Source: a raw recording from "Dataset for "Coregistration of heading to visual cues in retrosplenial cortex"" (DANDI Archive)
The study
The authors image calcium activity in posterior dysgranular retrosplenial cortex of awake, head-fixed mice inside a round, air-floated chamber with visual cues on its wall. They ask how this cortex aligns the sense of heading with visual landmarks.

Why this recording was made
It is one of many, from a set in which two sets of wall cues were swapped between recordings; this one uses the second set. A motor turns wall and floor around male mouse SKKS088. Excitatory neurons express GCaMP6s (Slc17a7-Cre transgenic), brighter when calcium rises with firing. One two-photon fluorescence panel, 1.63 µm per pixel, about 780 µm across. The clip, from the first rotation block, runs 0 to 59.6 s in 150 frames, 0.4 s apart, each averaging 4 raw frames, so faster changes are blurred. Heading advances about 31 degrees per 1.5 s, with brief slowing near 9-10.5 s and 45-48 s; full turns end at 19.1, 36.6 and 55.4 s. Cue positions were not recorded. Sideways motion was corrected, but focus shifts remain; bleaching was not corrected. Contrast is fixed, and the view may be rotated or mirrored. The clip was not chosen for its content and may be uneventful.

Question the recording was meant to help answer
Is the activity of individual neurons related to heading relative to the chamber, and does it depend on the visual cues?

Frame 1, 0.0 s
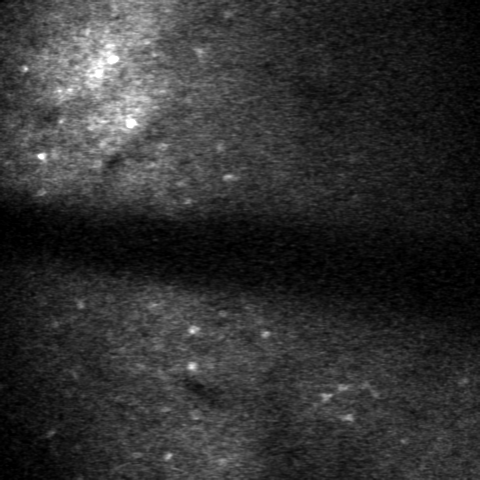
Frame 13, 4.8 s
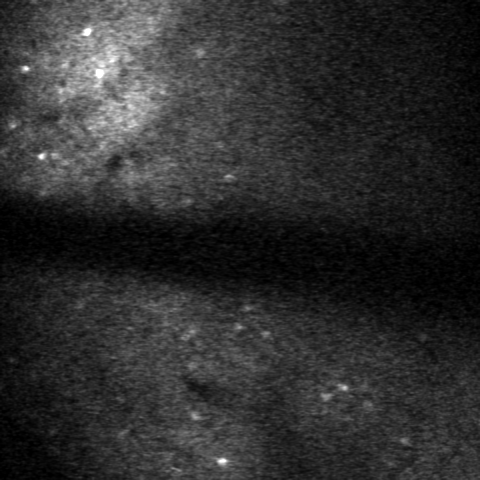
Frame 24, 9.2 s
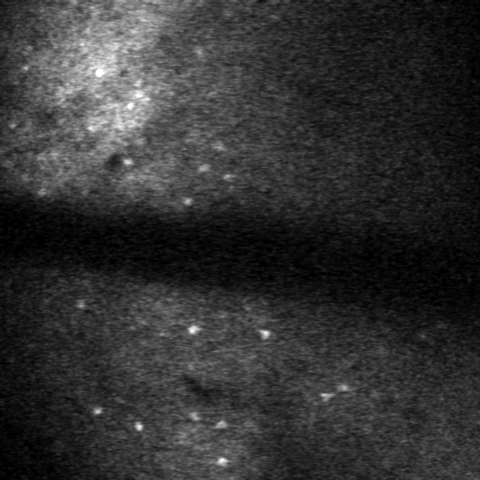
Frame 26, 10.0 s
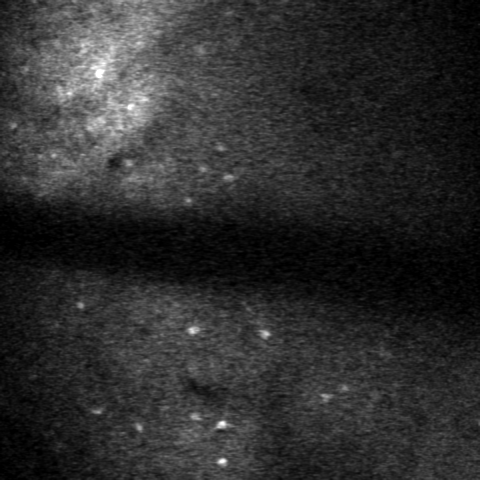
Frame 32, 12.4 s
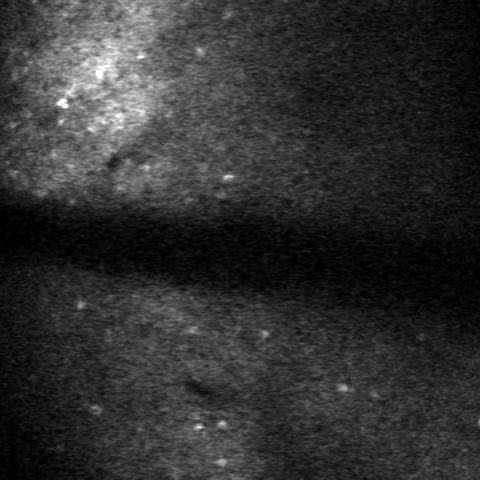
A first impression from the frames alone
Joint events may follow a clock of roughly 10 s rather than the chamber's half turn. The notes place the joint events (near 23, 33, 42 and 52 s) about half a turn apart. The two trio cells beyond the shadow are also bright together at 0-1.6 s and 9.2 s. At about 21 degrees per second, 9.2 s is near 190 degrees, which fits neither of the two opposed heading ranges. Counted in time, events at about 0-1, 9, 22, 33, 42 and 52 s are spaced about 9-13 s. Half a turn lasts about 9 s, so angle and time are nearly confounded here. An infraslow rhythm near 0.1 Hz (arousal, stepping bouts or vasomotion) is an untested rival to bidirectional heading tuning. The rhythm is inference from few events.

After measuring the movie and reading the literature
Joint brain-cell flashes show no reliable 10-second clock
A few mouse brain cells on both sides of a blood-vessel shadow flash together five times in one minute, too few to show a 10-second clock, and whole-field activity in none of six movies keeps such a clock, although these few cells alone cannot settle whether time or the turning room sets their timing.

The decisive tests (other speeds, reversal, dark or stationary blocks, pupil, stepping) cannot be run on these one-minute clips. What follows is what the clips can say.

Retrosplenial neurons brighten together in a few episodes. Two neurons beyond the vessel shadow join a corner soma in five episodes: 0.8, 23.6, 33.6, 42.4 and 52.4 s. At 9.6 s only the two lower cells are active; neither candidate corner soma joins. The chamber was pausing then, at 144 degrees, not about 190 as noted. That event and the first fit neither opposed heading range, so the first reader's doubt about pure two-way tuning is fair.

A clock does not follow. There is a 14 s gap. Searched over 7-14 s, the events are no more regular than chance (p 0.10-0.41), and summed traces no more periodic than smooth noise (p 0.25-0.44). Whole-field activity shows no significant clock in any of six movies (p 0.24-0.97). A tight clock would be found; a loose one (1.5 s jitter) only 18% of the time. The lower cells do not repeat the pattern in the one other movie of the same field. Vessel width and image shifts do not follow the events.

Two pauses allow a partial separation of time from angle. Moving them to 1,406 other placements shows that the true heading fits all 176 regions better than all but 0.07% of placements at two repeats per turn, and 2.6% at four. For the trio this test is inconclusive (p 0.09), all three of its cells fit a free-period clock better than a fixed half turn, and its half-turn onset test is null (p 0.24). So the field leans to angle, while the trio remains unresolved.

Much two-per-turn activity is shared: half-to-half agreement falls from 0.34 to 0.14 without three common components. It also repeats in a movie of another mouse, so it is not specific to these cues. I conclude that irregular shared episodes mixed with heading- or cue-locked responses are most likely (about 62%). Their cause is untested.

One post hoc by-product is steadier than the finding. Four-per-turn activity appears in both clips of this mouse with the second cue set and not in its clip with the first. Few cells carry it strongly (6 of 176, 2 of 181, 0 of 202), and one of two second-set clips from other mice lacks it. The source divides the wall into four different panels, so panel or border responses are plausible, but untested. Multi-peaked retrosplenial tuning is known where the environment is symmetric (PMC9761682).

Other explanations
1. Pure two-way heading or landmark tuning of the trio (about 20%). For: the last 4 of 5 events alternate near 55/262/82/258 deg; 10 of 176 cells in main have R2>0.2 at 2 per turn against 2.5 at neighbouring frequencies. Against: first event and the pair's event lie off-angle (336, 144 deg); onset test p 0.24; 2 of 6 half-turn passes lack the full trio. Two-per-turn phase repeats between halves in 3 of 6 movies (main, rec_16005627, rec_16005673), so it is not specific to one cue set.
2. Neuronal rhythm near 0.1 Hz from arousal or stepping (about 13%). For: last four events 8.8-10 s apart; better free-clock fits of the trio cells; a loose rhythm would be missed (18% power at 1.5 s jitter). Against: 0 of 6 movies significant; 14 s gap; pause-placement test favours heading for the field.
3. Vasomotion (about 1%). Vessel-band width R2 0.09 near 10 s, r -0.09 with population activity; crude measure of a blurred shadow.
4. Motion, focus or light leak (about 2%). Shifts have R2 at most 0.03 near 10 s. Against this reading: similarity to the mean image has R2 0.21-0.25 and neuropil 0.19 at this period, though both also follow cell activity; axial focus was not measured directly. Darkest pixels have R2 0.14 at 2 per turn but follow bright tissue, r 0.81.

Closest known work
NEAREST OPENED: PMC9761682, Zhang et al. 2022 (passages): rat retrosplenial cells with two- and four-fold directional tuning matching environment symmetry, often kept in the dark. Same: multi-peaked retrosplenial direction tuning. Differs: freely moving rats, compartments with true symmetry. Left as new here: nothing for the clock; only a four-per-turn component in a chamber with four different wall stimuli.
PMC10082791 (opened, passages): same data; landmark and alignment cells peak twice per turn with symmetric cues. Differs: four different quadrants here.
PMC11023696 (opened, passages): vasomotion near 0.1 Hz, intermittent, and vasomotion locked to moving visual stimuli. Differs: vessels, not somata.
PMC10423917 (opened, passages): spontaneous low-frequency neural and haemodynamic oscillations in awake and anaesthetised mice. Differs: no landmarks, no single cells.
Abstract only: PMC6055052 (model of bidirectional retrosplenial cells), PMC7064342 (visual landmarks in head-fixed mouse retrosplenial cortex), PMC10781645 (minute-scale entorhinal sequences, far slower).

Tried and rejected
Both possible corner somata; periods 7-14 s on onsets and summed traces; random-event, AR(1), AR(2), independent-shift and pause-placement nulls. Main AR(1) p 0.064 became 0.44-0.46 under AR(2). A 0.6 s calcium lag changed nothing. Coactivity of a wider set (pair r 0.37 in main, 0.00 in rec_16005628) was dropped as evidence: the set was selected in main and the focal plane may differ. Matching of the lower cells in rec_16005627 (field shifted 125,87 px) was unreliable.
DATA PREPARATION: averaging 4 raw frames (0.4 s), 0.7 px smoothing, rigid shifts and fixed contrast should not create 9-14 s intervals (established knowledge), though averaging blurs onsets by up to 0.4 s. The 60 s excerpt matters most: it holds only 5-6 events and two pauses, so apparent regularity can arise by chance. A single imaging plane leaves focus shifts possible. If the file's 20 frames/s were right, all periods would halve; regularity and angle tests would change little if the heading clock scales too.

